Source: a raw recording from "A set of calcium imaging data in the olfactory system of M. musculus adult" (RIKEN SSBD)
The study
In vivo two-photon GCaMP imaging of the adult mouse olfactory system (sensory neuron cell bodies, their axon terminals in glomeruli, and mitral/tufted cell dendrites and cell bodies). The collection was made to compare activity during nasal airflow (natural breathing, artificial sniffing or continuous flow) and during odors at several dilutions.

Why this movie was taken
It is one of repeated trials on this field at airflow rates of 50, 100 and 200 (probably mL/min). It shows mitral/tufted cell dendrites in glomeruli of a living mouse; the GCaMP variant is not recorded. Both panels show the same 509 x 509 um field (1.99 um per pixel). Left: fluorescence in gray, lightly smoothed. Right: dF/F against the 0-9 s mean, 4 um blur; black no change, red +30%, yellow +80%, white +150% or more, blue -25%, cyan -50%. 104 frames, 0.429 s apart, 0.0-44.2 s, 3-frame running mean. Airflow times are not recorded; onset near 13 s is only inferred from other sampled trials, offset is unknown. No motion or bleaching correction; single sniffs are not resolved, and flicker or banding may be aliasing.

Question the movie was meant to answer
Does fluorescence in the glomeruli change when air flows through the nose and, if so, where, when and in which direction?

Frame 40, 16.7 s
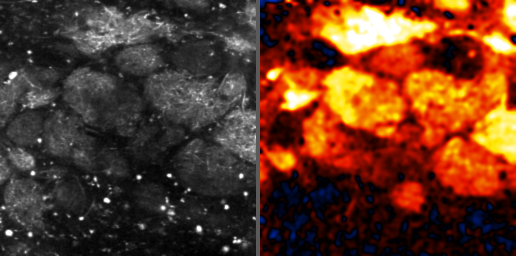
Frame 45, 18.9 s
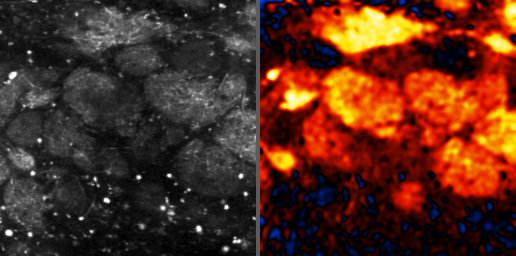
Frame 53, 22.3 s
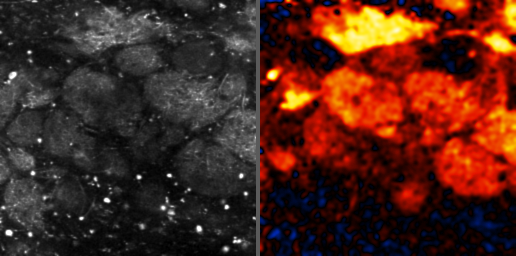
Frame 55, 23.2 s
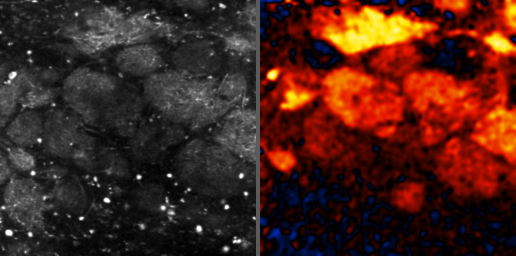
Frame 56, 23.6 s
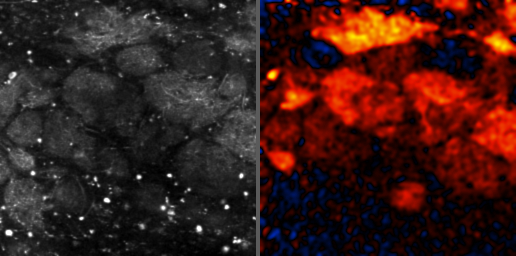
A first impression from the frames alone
A cell-sized body turns on strongly during airflow and switches off with it. Seen: a compact body, roughly soma-sized, is inconspicuous at 13.7 s but among the brightest objects by 15.0 s. It stays far above its mean while the adjacent upper left-hand tuft fades, still shines at 23.6 s, is much weaker at 24.0 s and is gone from the map by 24.5 s. The notes do not describe it. It sits at or beside the thin process that fluctuates before airflow. Inference: it may be a tufted or other juxtaglomerular cell body, with the process as its dendrite. Its near-plateau would mean somatic activity adapts less than the local tuft. A bright structure pushed into focus during flow would look similar.

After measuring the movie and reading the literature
One cell body outlasts its fading glomerulus during airflow
When air flowed through a mouse's nose, one cell body beside a cluster of nerve-cell branches lit up together with the cluster but stayed brighter while the cluster faded, at the two higher airflow rates in all five recordings measured, before both went dark.

What could not be tested comes first: which cell this is, which process belongs to it, and whether it fires throughout. Those need a z-stack, a label or electrophysiology. Airflow times are not recorded, so the link to flow is by timing. This is one cell in one field.

The bright body is real. It is about 18 x 11 um and at rest looks like a ring with a dark centre, as GCaMP-filled somata do. It responds in all six movies measured. It is not a late responder: it trails the tuft by less than 0.2 s at onset and collapses within 0.1 s of it in five of five movies at rates 100-200.

The plateau is partly display. Many soma pixels clip, and the colour map tops out. In pixels that never clip, the soma still keeps 0.55-0.68 of its peak at 21-23 s, against 0.28-0.42 for the tuft, in five of five movies. With local background removed it keeps 0.67-0.83, above every tuft pixel in each movie. A looser mask with more neuropil gives only 0.48-0.57, within reach of the best tuft pixels in two movies. In the single movie at rate 50, soma and tuft are both brief, so slow clearance does not explain the plateau and the effect is confined to higher flow.

It is not a focus change: static spots are steady, and the frame does not shift.

A compressive indicator could also flatten the soma. Taking the rate-50 decline as a calibration, the never-clipped soma core exceeds the expected level in five of five movies, clearly in 200_4 (0.72 against 0.44) and 100_2 (0.67 against 0.35), narrowly in 200_3 (0.76 against 0.68). Against this, the looser mask shows no excess in 200_1 to 200_3, and the calibration is one movie. Compression contributes but probably is not everything.

The first reader's connection is probably wrong: the thin process fluctuating before airflow does not follow the soma. A second process from the soma's tip towards the tuft turns on with it yet keeps only 0.27-0.49. If it is the soma's dendrite, soma and dendrite differ; that is inference.

The nearest known work compared glomerulus and somata under odor and found different time courses (PMC3578271); tufted somata responding to clean air are also known (PMC6597857). What is left as new is the plateau during sustained airflow. The record has no text on it, and the probable source paper could not be read.

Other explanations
1. Indicator compression plus clipping. For: core pixels clip; soma-against-tuft curves are bowed; the looser mask in 200_1 to 200_3 sits near the rate-50 falling limb. Against: never-clipped core pixels exceed that limb in 5 of 5, though by little in 200_3. Contributes; as the whole explanation about 25%.
2. Pooling: the tuft averages many cells, so this cell's own tuft may adapt as little as its soma. For: retention varies within one area, 0.40 in the tuft and 0.16 above it; each pixel still mixes dendrites. Against: no tuft pixel reaches the core soma value in 5 of 5, and the background-subtracted putative dendrite keeps 0.27-0.49. But that process is not shown to belong to this soma. About 40%, compatible with better-held somatic fluorescence.
3. Focus or motion. Against: static spots unchanged, no shift, repeats at different focus. For: the small spot beside the soma rises 22% at peak, though it is -3% at 17-19.5 s, which fits neuropil blur. Under 3%.
4. Slow somatic calcium clearance. Against: offset matches the tuft; rate 50 decays fast. Under 5%.
5. Not a mitral/tufted cell. The label comes only from the record; size cannot exclude it. About 15%.

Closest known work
NEAREST: PMC3578271 (Homma 2013; passages opened): glomerulus and juxtaglomerular somata compared in one plane; respiratory modulation is strong in the glomerulus and greatly reduced in cells (11 of 12 additional examples). Same: soma and glomerulus differ in time course. Differs: odor, synthetic dye, no comparison of decay during sustained airflow in the passages read. Left as new: one soma holding a plateau during about 10 s of airflow while the local tuft fades.
PMC6597857 (2019; passages opened): 22 of 231 superficial tufted and 0 of 89 mitral cells responded to clean-air inhalation. Differs: single inhalations, no 10 s plateau.
PMC6397951 (2019; passages opened): juxtaglomerular time courses are set mainly by glomerulus. Differs: odor, brief stimuli.
PMC8474650 (2021; passages opened): mitral/tufted dendrites adapt to repeated odor more than receptor terminals. No soma-tuft comparison in the passages read.
PMC13116878 (2026; passages opened): nasal airflow drives glomerular activity. No single-soma plateau in the passages read.
PMC3027679 (2011; passages opened): rat mitral/tufted units adopt respiratory patterning under airflow. Unit recordings only.
PMC12044044 (2025; passages opened): long-lasting tufted-to-mitral excitation in slice; a possible mechanism only.

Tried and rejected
- Whole-soma trace: up to 63% of pixels clip; redone on never-clipped pixels.
- Clipped-core equal-tuft test replaced by never-clipped core pixels.
- Thin process as its dendrite: no resting correlation.
- Focus shift: static spots unchanged.
- Late soma onset: not supported.
- Soma-tuft plateau fluctuations: correlations -0.21 to 0.86 in the 100-200 movies, inconclusive.
- Transfer model from rate 50: weak, training peak clipped and the saturating term unused for the tuft input.
- First unclipped soma selection failed in 50_3; replaced.
- Could averaging produce it? The 3-frame mean and smoothing apply equally to soma and tuft and span 1.3 s, too short for a plateau of several seconds. Clipping and spatial blur do affect its size. Raw unclipped data were not available.

